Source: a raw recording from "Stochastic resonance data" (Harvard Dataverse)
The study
The authors patch-clamp isolated rabbit sinoatrial node (heart pacemaker) cells in current clamp (perforated patch), inject sine-wave or noise currents of different amplitudes, and image calcium, to examine the role of stochastic resonance in these cells.

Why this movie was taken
It is one of forty calcium recordings, some possibly repeat trials on one cell; it was not chosen for what it shows. No current is injected from 0 to 10 s (frames 1-250), so the cell is its own baseline; 25 pA white-noise current is injected through the patch pipette from 10 to 20 s (frames 251-500). This timing comes from the protocol and is consistent with the voltage trace, which is not shown. No drug is listed. Top: calcium indicator fluorescence (dye not recorded), grey, fixed contrast. Bottom: same field as smoothed dF/F, black 0 to white 1.25, relative to each pixel's slowly varying 25th percentile; movement or focus shifts also show here. 500 frames, 40 ms each, each averaging 4 camera frames (100 per second, inferred), binned 2x2; pixel size unknown. Other cells or debris may be in view. Straight horizontal steps or fine grids are probably camera artefacts; the stack may have been filtered in time. Brightness is not comparable between movies.

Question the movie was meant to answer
Does the cell's calcium activity differ between the baseline and noise-current periods, and if so, how?

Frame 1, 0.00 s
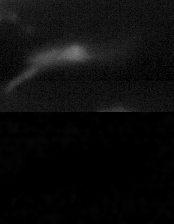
The system is a single pacemaker cell from the rabbit sinoatrial node, loaded with a calcium indicator: a slender cell with a thicker body and a thin process trailing from one end. Its brighter region is probably where the cell is thickest or holds the most dye, perhaps around the nucleus. The faint extension beyond it could be out-of-focus cell or the patch pipette.

From other work, such cells fire by coupling two oscillators. Membrane currents, including the funny current and calcium channels, depolarize the cell in diastole, while the sarcoplasmic reticulum releases local calcium through ryanodine receptors. That calcium drives inward current through the sodium-calcium exchanger, helping the membrane reach threshold. The action potential then triggers cell-wide release, and SERCA and the exchanger clear the calcium. Some isolated cells stay dormant, with weak or uncoordinated release.

The experiment asks whether noise current can help subthreshold fluctuations reach threshold, which would be stochastic resonance.

No current is flowing yet. The cell's calcium is near its own baseline, since dF/F is almost zero along body and process, with no local release visible. One frame cannot distinguish a pause between beats from dormancy. A second cell may lie at the field edge.

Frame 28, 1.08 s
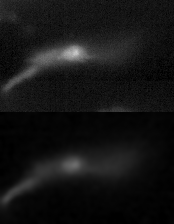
The cell fires a spontaneous beat with no injected current, so it is not fully dormant, though one beat says nothing yet about rhythm. Before it, calcium rises weakly twice along the cell, peaking near 0.16 and 0.32 s at no more than about a tenth of the beat, with a ring around a darker centre in the thick region. These are probably small ryanodine-receptor releases, subthreshold depolarizations or both, and they may help bring the membrane toward threshold.

Between 0.56 and 0.72 s calcium then rises throughout the body and process, most likely because an action potential opened L-type channels and triggered ryanodine-receptor release along the whole cell. The rise is too fast here to show a starting site.

The extension beyond the body rises too, so it is part of the cell rather than the pipette. The process shifts sideways and reaches the field edge, leaving a dark dF/F strip beside it, then largely returns: probably contraction, which also distorts dF/F there.

Calcium is still high at 0.88 s but mostly cleared by 1.08 s, presumably by SERCA and sodium-calcium exchange. The thick, bright region lags, consistent with a nucleus, where calcium must diffuse out before it is pumped away.

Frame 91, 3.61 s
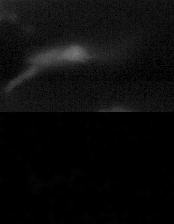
The cell finishes clearing its beat and then rests without firing again, though it is not fully quiet. Residual calcium is faint at 1.52 s and gone by 1.92 s, with the presumed nucleus and the thin process among the last places to clear. The nuclear lag fits slow diffusion out to the pumps; the process's apparent lag may partly be movement, since its tip is still slightly displaced at 1.08 s and settles back later, probably as contraction relaxes.

At 2.08 to 2.12 s calcium rises weakly in process, body and nuclear rim together, about a twentieth of a beat, and fades within 0.15 s. Such synchrony suggests a small subthreshold depolarization, or release at many sites at once. Fainter patches confined to the body between nucleus and process follow near 2.5 and 3.3 s, probably local ryanodine-receptor release. None brings the membrane to threshold.

The pause since the upstroke is now about 3 s. Rabbit pacemaker cells selected as fast-beating at 35 °C cycle about every 0.4 s (PMC3695077), so this cell is slow or irregular, perhaps because its diastolic depolarization is too weak to reach threshold. This leaves room for noise to raise the firing rate later.

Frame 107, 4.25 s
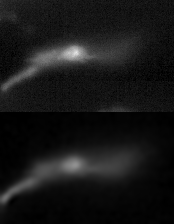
The cell fires a second spontaneous beat, still without injected current, about 3.2 s after the first. It is therefore beating slowly rather than dormant, though one interval cannot show how regular it is.

At 3.73 s calcium is still near baseline. By 3.81 s it rises weakly in the process and body together, and as a ring around a darker centre in the thick region. The ring strengthens the nucleus reading: ryanodine-receptor release probably raises calcium in the surrounding cytosol first, and calcium then diffuses inward. The near-simultaneous rise fits action-potential-triggered release better than a slow wave, but its origin and any preceding diastolic release remain unresolved.

By 3.93 s calcium is high throughout, including the far extension, and the process is again pulled sideways, probably by contraction. Calcium falls steeply from 4.05 to 4.25 s as the process starts to return. The presumed nucleus now stands out brightest, filling late and emptying late.

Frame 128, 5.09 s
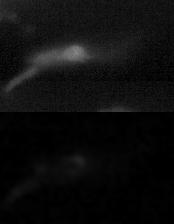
The cell clears its second beat, then calcium starts to rise again, probably as the upstroke of a third beat. SERCA and sodium-calcium exchange presumably do most of the clearing: calcium falls steeply to 4.41 s, then more slowly. Body, process and far extension are almost back to baseline by 4.65 to 4.81 s, while the presumed nucleus keeps a faint residue nearly to 4.97 s, repeating its late emptying.

At 5.09 s a weak rise appears in the process and body, strongest as an arc along one side of the presumed nucleus, with the centre still dark. This repeats the early pattern at 3.81 s, as expected if release fills the cytosol before calcium diffuses into the nucleus. The far extension has not clearly risen, so a smaller, subthreshold release remains possible until the signal grows.

If this is a beat, it comes only about 1.3 s after the last, against 3.2 s before, so the baseline rhythm is irregular without injected current.

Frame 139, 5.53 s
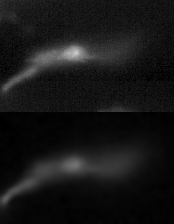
The cell completes its third spontaneous beat, so the weak rise at 5.09 s did lead into a whole-cell transient rather than fading as a subthreshold release. Whether that rise was late diastolic release or the first milliseconds of the action-potential response cannot be separated at 40 ms per frame. The beats now fall at roughly 0.6, 3.8 and 5.1 s, confirming an irregular baseline rhythm without injected current.

By 5.17 s calcium is up in the process, body and far extension, with a clear ring around a darker centre in the presumed nucleus. The centre fills by 5.25 s and stands out above the fading cytosol by 5.45 s, again as expected from diffusion in and out.

Near the peak, at 5.25 to 5.29 s, the process is pulled sideways and the far extension sharpens into a narrow band, then blurs again. Contraction probably brings the extension into focus, so its high dF/F may overstate its calcium. By 5.53 s the process is returning and most calcium has been cleared.

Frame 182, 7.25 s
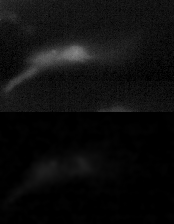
The cell clears its third beat, then shows weak calcium release without a full beat. A small rise in body, nucleus and process at 6.01 to 6.05 s interrupts the decline, so release can recur within about 0.9 s of an upstroke. Calcium is back near baseline by 6.41 s, and at 6.69 s only faint patches appear.

From 6.85 s calcium climbs in process, body and around the nucleus within about 80 ms, with the centre darker at 6.93 s. The body then peaks alone near 7.01 s at about a tenth of a beat, while the far extension barely responds. The signal falls to a low plateau, still weak and patchier at 7.25 s, in the body and along the nucleus's far side.

Earlier transients filled the whole cell, nucleus included, within about 0.2 s and pulled the process sideways; this one does neither. The nearly simultaneous start suggests a small subthreshold depolarization, with ryanodine-receptor release in the body adding to it; many sparks at once could look the same. The sodium-calcium exchange current has not yet brought the membrane to threshold. It is the kind of near-threshold state that noise might tip into firing.

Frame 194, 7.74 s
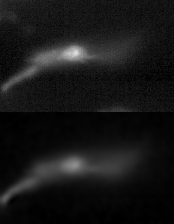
The cell fires its fourth spontaneous beat, so the weak calcium release already under way ended in a full action-potential-like transient rather than failing. Because it began about 0.45 s before the upstroke, it fits late diastolic release, whose sodium-calcium exchange current probably helps depolarize the membrane. Without voltage it could instead accompany a slow depolarization already under way, and it had fallen to a plateau rather than growing before the jump.

By 7.33 s calcium is up throughout body, process and far extension, shortly after appearing as a ring around a darker presumed nucleus. That speed fits excitation rather than a creeping wave. Calcium is highest at 7.41 to 7.49 s, when the process is pulled sideways and the extension sharpens into narrow strands, probably contraction changing its focus and inflating its dF/F. By 7.74 s most cytosolic calcium has been cleared, and the nucleus stands out as it empties late.

Intervals so far are about 3.2, 1.3 and 2.2 s: slow, irregular firing without injected current.

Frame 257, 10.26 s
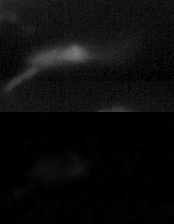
The cell clears its fourth beat, rests, then releases calcium locally and weakly before the noise current starts. At 8.18 s only a trace remains, strongest in the presumed nucleus, and by 8.58 s the cell is at baseline. At 9.42 s calcium rises in one patch of the body, between the nucleus and the process, while the nucleus and far extension stay quiet. This is probably a cluster of ryanodine receptors releasing spontaneously, perhaps as refilled stores make release more likely. A second, fainter and broader patch appears in the body at 9.78 to 9.82 s and fades by about 9.9 s. Neither grew into a beat.

The baseline therefore ends with four beats in 10 s. As noise begins the cell is essentially quiet, and it stays so to 10.22 s. At 10.26 s the body and nuclear rim show a slight new rise around a darker centre. It is separate from the earlier local release and comes soon after noise onset, as a noise-driven depolarization would, but similar weak rises occurred at baseline, so the current cannot yet be credited.

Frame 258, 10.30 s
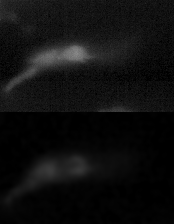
The cell raises calcium almost everywhere at once, its first clear response with noise current flowing; it could be the foot of a fifth beat or a small subthreshold transient. Within one 40 ms frame calcium goes from barely above baseline to a clear but modest level throughout the process and body and around the presumed nucleus, whose centre stays darker, with a faint rise now in the far extension. Such a near-simultaneous rise fits a depolarization opening L-type channels and recruiting ryanodine receptors along the cell, rather than a wave spreading from one site.

The signal is still far below earlier peaks and the process has not been pulled sideways. Its size matches the first weak frame of the second beat, so at this moment an action potential and a depolarization that stays below threshold look alike.

The last full beat was about 3 s ago, within the baseline range of 1.3 to 3.2 s. A depolarizing swing of the noise may have caused the rise, but the cell could equally have produced it on its own; only what follows can separate these.

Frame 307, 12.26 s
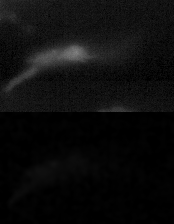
The cell produces a run of five small calcium transients but no full beat. The rise at 10.30 s peaks at 10.34 s, at about a seventh of a full beat, and is mostly gone within 0.2 s. Smaller ones follow near 10.74, 11.14, 11.82 and 12.08 s, about a twentieth to a tenth of a beat. Each rises within one to three frames in process, body and nuclear rim together, and the process is not visibly pulled.

Such synchrony is hard to explain by a release wave from one site. More likely each is a subthreshold depolarization that opens some calcium channels and recruits a few ryanodine receptors along the cell; scattered simultaneous release is the alternative. The balance varies: the body is strongest at 10.34 s, the presumed nucleus and its rim at 11.14 and 11.82 s, so local release probably contributes unequally.

Noise swings are a plausible trigger, since the run begins 0.3 s after the current and is denser than any at baseline. Single or paired events of similar form occurred without current, however, so the cell's own activity could contribute. After 2.3 s of noise full beating has not sped up; the membrane seems to approach threshold repeatedly without crossing it.

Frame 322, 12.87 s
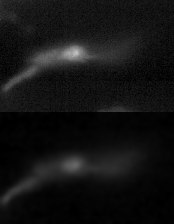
The cell fires its first clearly full-sized beat under noise current, about 2.3 s after the current began and 5 s after the last full beat, longer than any baseline interval. Five small transients filled the later part of that gap, so the membrane was probably being depolarized repeatedly without reaching threshold, and noise has not yet sped up firing.

Calcium jumps from a faint diffuse rise to a strong signal along the whole cell within 80 ms, as expected from an action potential rather than a wave. The last small transient had largely faded, about 0.2 s earlier, so it did not simply grow into this beat, though it may have left the membrane closer to threshold. Nothing shows whether a noise swing triggered it. The nucleus again starts as a ring, then fills.

Around 12.46 to 12.59 s the process is pulled sideways and the extension sharpens, so contraction probably inflates its dF/F again. The transient is as large as the biggest baseline beat, so stores were well filled. By 12.87 s the process has nearly returned, and SERCA and exchanger have presumably cleared most cytosolic calcium, leaving the nucleus emptying last.

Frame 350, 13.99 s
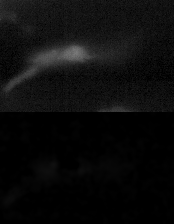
The cell finishes clearing its beat, rests, and then may be starting to release calcium again. Body, process and far extension are nearly at baseline by 13.23 s, and the presumed nucleus keeps only a trace at 13.43 s. Clearance therefore takes about 1 s from the upstroke, much as after the baseline beats, so noise current has not visibly changed removal by SERCA and the exchanger.

From about 13.5 to 13.95 s the cell shows no cell-wide transient even with noise flowing, only a very faint spot at the nuclear edge near 13.71 s. This contrasts with the run of small transients before the beat. Its stores may still be refilling or its ryanodine receptors recovering, or the noise may simply not have depolarized it enough.

At 13.99 s calcium seems to rise very slightly in the body beside the nucleus, in the process and at the nuclear rim, with the centre dark. That pattern has preceded full beats, but also small events that failed, and this rise is barely above the background flicker. If it becomes a beat, the interval would be about 1.7 s, within the baseline range, so it would not by itself show that noise speeds firing.

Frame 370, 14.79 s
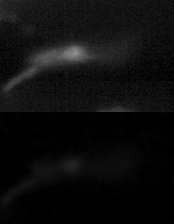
The cell fires its second full-sized beat under noise current, so the faint rise at 13.99 s, beside and around the presumed nucleus, came just before a whole-cell transient. Only one frame separates it from the steep rise, so it may be the foot of the upstroke rather than diastolic release. By 14.11 s calcium is high along the whole cell, again fitting an action potential, and the pulled process and sharpened extension suggest contraction, which inflates their dF/F.

The body's peak is about 10% lower than after the 5 s pause and it stays above half height for a slightly shorter time, much like the baseline beat that came 1.3 s after its predecessor. The stores or ryanodine receptors have therefore probably not fully recovered within 1.7 s, though enough for a strong beat.

Cytosolic calcium falls most steeply before about 14.4 s, then more slowly, with a slight pause in the decline near 14.75 s that could be a small extra release. The nucleus stands out by 14.39 s and keeps a faint residue at 14.79 s, so clearance looks unchanged.

Two full beats in 4.8 s of noise roughly match four in 10 s at baseline, so faster firing is still not evident.

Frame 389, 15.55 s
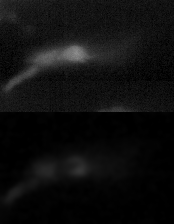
The cell finishes clearing its beat, rests, and then begins another calcium rise, probably the upstroke of its third full beat under noise. Calcium is close to baseline by 15.03 s, about 1 s after the upstroke, with the presumed nucleus keeping the last clear residue. Body, process and nuclear rim then stay quiet to 15.43 s, so no diastolic release is detectable, though small sparks could be missed.

By 15.55 s calcium is up in the process, the body and an uneven ring around the still-dark nuclear centre, with only a trace in the far extension. Going from rest to this whole-cell pattern within 120 ms suggests membrane excitation, perhaps a noise swing reaching threshold, more than a slow build-up of local release. The small transient at 10.30 s began similarly, however, so this rise could still fail.

If it becomes a beat, the interval is about 1.6 s, like the 1.7 s before it. Two short intervals in a row would hint at faster firing, but baseline also included one of 1.3 s.

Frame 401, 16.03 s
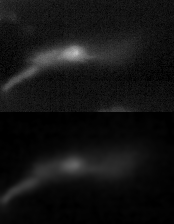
The cell completes its third full beat under noise current, so the rise at 15.55 s did not fail as the one at 10.30 s did. Within 80 ms calcium is high through the body, process and far extension, again fitting an action potential triggering ryanodine-receptor release along the cell. The presumed nucleus is still slightly darker at its centre at 15.63 s, then fills.

Calcium is highest around 15.71 s, whereas the process is pulled furthest sideways around 15.79 s. That short lag fits calcium activating the myofilaments, although the movement also distorts dF/F. The cytosol then clears steeply to 15.95 s, and the nucleus stands out from 15.87 s, so removal looks unchanged. The peak is again about 10% lower than after long pauses, fitting incomplete recovery of stores or ryanodine receptors.

Full beats under noise now fall at roughly 12.3, 14.0 and 15.6 s. After a slow start, the two intervals of about 1.7 and 1.6 s are more even than at baseline and shorter than two of its three. Noise may be helping the membrane reach threshold, but three beats in 6 s is close to the baseline rate, and two intervals could match by chance.

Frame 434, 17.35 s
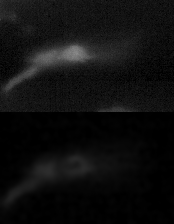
The cell clears its third beat under noise, rests, then releases calcium locally before a wider rise that may be another upstroke. The cytosol is nearly at baseline by 16.47 s and the presumed nucleus by 16.67 s, about 1.1 s after the upstroke, so removal still looks unchanged.

At 17.15 s a weak patch appears in the body between nucleus and process, while the rest stays quiet. Baseline patches arose in about the same region near 2.5, 3.3 and 9.42 s, so ryanodine receptors there may be especially prone to diastolic release, though all are faint. The patch has almost faded by 17.27 s. By 17.35 s calcium jumps modestly in that region, the process and the nuclear rim together, with the centre dark and the far extension barely raised. Because the patch did not spread continuously into this rise, a membrane depolarization is more likely than spreading release, helped by exchanger current from the patch, a noise swing, or both.

If it becomes a beat, the interval is about 1.8 s, within the baseline range. The small transient at 10.30 s looked similar, so it could still fail.

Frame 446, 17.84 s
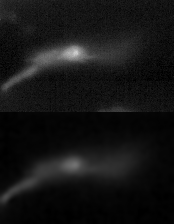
The cell fires its fourth full beat under noise current, so the wider rise at 17.35 s grew into a whole-cell transient. The local patch at 17.15 s led the upstroke by about 0.2 s but had faded before it. It could still have added exchanger current late in diastole, since membrane charge can outlast a brief release, but a noise swing could have fired the cell regardless. The longer weak release before the fourth baseline beat differed, because it persisted until the upstroke.

Calcium is high throughout by 17.43 s, again fitting an action potential, and peaks around 17.52 s. The process stays pulled to 17.60 s and the extension sharpens, so contraction probably inflates its dF/F. The cytosol then clears steeply to 17.76 s, leaving the presumed nucleus brightest; removal looks unchanged.

Since 12.3 s the intervals are about 1.7, 1.6 and 1.8 s, more even than the baseline's 3.2, 1.3 and 2.2 s. Four full beats in 7.8 s now slightly exceed the baseline rate, hinting that noise helps, though the 5 s gap around noise onset and the small numbers leave chance open.

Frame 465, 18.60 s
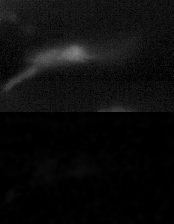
The cell finishes clearing its fourth full beat under noise and comes close to rest without firing again. SERCA and the sodium-calcium exchanger presumably do this work. Calcium falls quickly to 18.08 s and then more slowly, and body, process and far extension are almost at baseline by 18.20 s. The presumed nucleus keeps the last clear residue, which is nearly gone by 18.36 s, about 1 s after the upstroke. Noise current has therefore still not greatly changed removal, though raw fluorescence in the body levels off about 10% above its usual diastolic low.

A very small rise in nucleus, body and process together peaks near 18.44 s and then fades, much weaker than the small transients after noise onset. It may be another subthreshold depolarization or scattered release. At 18.60 s only faint, shifting patches remain, too weak to call local diastolic release.

The cell has now rested about 1.2 s since its last upstroke. If the recent 1.6 to 1.8 s intervals continue, it should fire near 18.9 to 19.2 s, so a much longer pause would weaken the hint that noise makes beating more regular.

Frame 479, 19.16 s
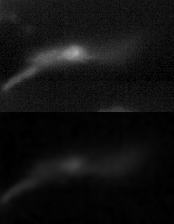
The cell fires its fifth full beat under noise current, earlier than I expected, about 1.3 s after the last upstroke. It goes from near rest at 18.60 s to high calcium in body, process and far extension by 18.68 s, with no detectable build-up of local release immediately before. That fits a membrane trigger, possibly a noise swing, although small sparks could be missed and the cell could have fired unaided.

Calcium again forms a ring around the darker presumed nucleus, then fills it by 18.80 s. The process is pulled sideways at 18.80 to 18.88 s and the extension sharpens, so contraction probably inflates their dF/F. The body's peak is again about 10% lower than after long pauses, as at the baseline beat with the same 1.3 s interval, so recovery time rather than noise probably sets its size. The cytosol clears steeply to 19.08 s, leaving the nucleus brightest; removal looks unchanged.

Intervals since 12.3 s are now about 1.7, 1.6, 1.8 and 1.3 s, still more even than at baseline. Five full beats in 9.2 s against four in 10 s modestly supports more regular firing under noise, but one trial with a long initial gap cannot exclude spontaneous drift.

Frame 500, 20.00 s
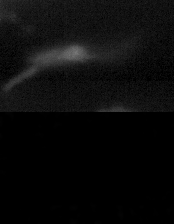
The cell clears its fifth beat under noise and stays at rest to the end of the recording, about 1.35 s after that upstroke. This pause is within its recent intervals, so it does not show firing slowing again. The presumed nucleus and process keep a weak residue at 19.32 s that is almost gone by 19.44 s. The transient is as brief as the baseline beat that followed a similarly short interval, so removal by SERCA and the exchanger looks unchanged. The dF/F background goes unusually dark because its baseline estimate is too high near the end; raw fluorescence keeps falling to 20 s and shows no new release.

Overall, the cell fired four full beats in 10 s at baseline and five under noise. Noise began with a run of five small cell-wide transients in about 1.8 s; baseline had scattered ones, none as large as the first of the run. After a 5 s gap spanning noise onset, intervals settled at 1.3 to 1.8 s, against 1.3 to 3.2 s before. Noise swings may help a near-threshold membrane approach threshold and fire more regularly, while transient spread and clearance look similar. One trial without a return to no current cannot separate stochastic resonance from drift or chance.

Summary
This rabbit pacemaker cell probably fires when membrane currents and sarcoplasmic reticulum release together bring it to threshold. The action potential then presumably opens calcium channels and triggers ryanodine receptors along the whole cell, and SERCA and the sodium-calcium exchanger clear the calcium in about 1 s. Voltage is not shown, so these steps are inferred from calcium.

Without current, the cell fired four full beats, near 0.6, 3.8, 5.1 and 7.3 s, with intervals of 3.2, 1.3 and 2.2 s. Small cell-wide rises (0.16, 0.32, 2.1, 6.0 and 6.9 s) and faint local patches in the body (2.5, 3.3, 9.4 and 9.8 s) came between them. From 0.3 s after noise began, five small cell-wide transients ran from 10.34 to 12.1 s. Full beats followed near 12.3, 14.0, 15.6, 17.4 and 18.7 s, and the cell ended at rest. In each beat, calcium rose almost everywhere within about 0.1 s, the process was pulled sideways, probably by contraction, and the presumed nucleus filled and emptied late.

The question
The movie answers this partly. Calcium activity differed in timing more than in form. The number of full beats barely changed (four against five), and noise did not speed full beating at once: a gap of 5 s spans its onset. That gap was not silent. The five small transients (10.34, 10.74, 11.14, 11.82 and 12.08 s) form the densest run in the movie and the first is its largest small event, a seventh of a full beat. They fit noise repeatedly depolarizing the membrane without reaching threshold, although similar, sparser events occurred without current. Another recording in the deposit with the same noise amplitude also showed more small transients during noise than before. From 12.3 s, intervals settled at 1.7, 1.6, 1.8 and 1.3 s. Spread and clearance look similar once the preceding interval is matched (5.15 with 18.65 s). Noise may help a near-threshold membrane fire more regularly, but one trial, few intervals and no recovery period cannot exclude drift or chance.

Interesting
1. The thick region starts as a ring around a darker centre, then outlasts the cytosol (3.81 to 4.25 s; 15.55 to 16.03 s). It is probably a nucleus that calcium enters and leaves by diffusion; in rat ventricular cells the nuclear transient is likewise delayed and slower (PMC6373492). I am fairly confident of the lag, less of the identity, since dye can behave differently in nuclei. A nuclear stain with confocal line scans would test it.

2. The body between nucleus and process released calcium locally near 2.5, 3.3, 9.4 and 17.15 s, the last about 0.2 s before a beat but already fading. It may hold release-prone ryanodine receptors. Confidence is moderate that the site recurs, low that it triggers beats. Faster imaging with voltage, receptor staining and ryanodine could test this.

3. The small transients rise nearly everywhere at once without pulling the process. They may be subthreshold depolarizations opening some calcium channels, or synchronized release. Confidence is moderate; aligning them with the voltage trace and injected current would decide.

4. Beats after 1.3 to 1.7 s peak about 10% lower than those after 2 s or more, with or without noise. Incomplete recovery of stores or ryanodine receptors is likely; paired stimuli with store measurement would test it.

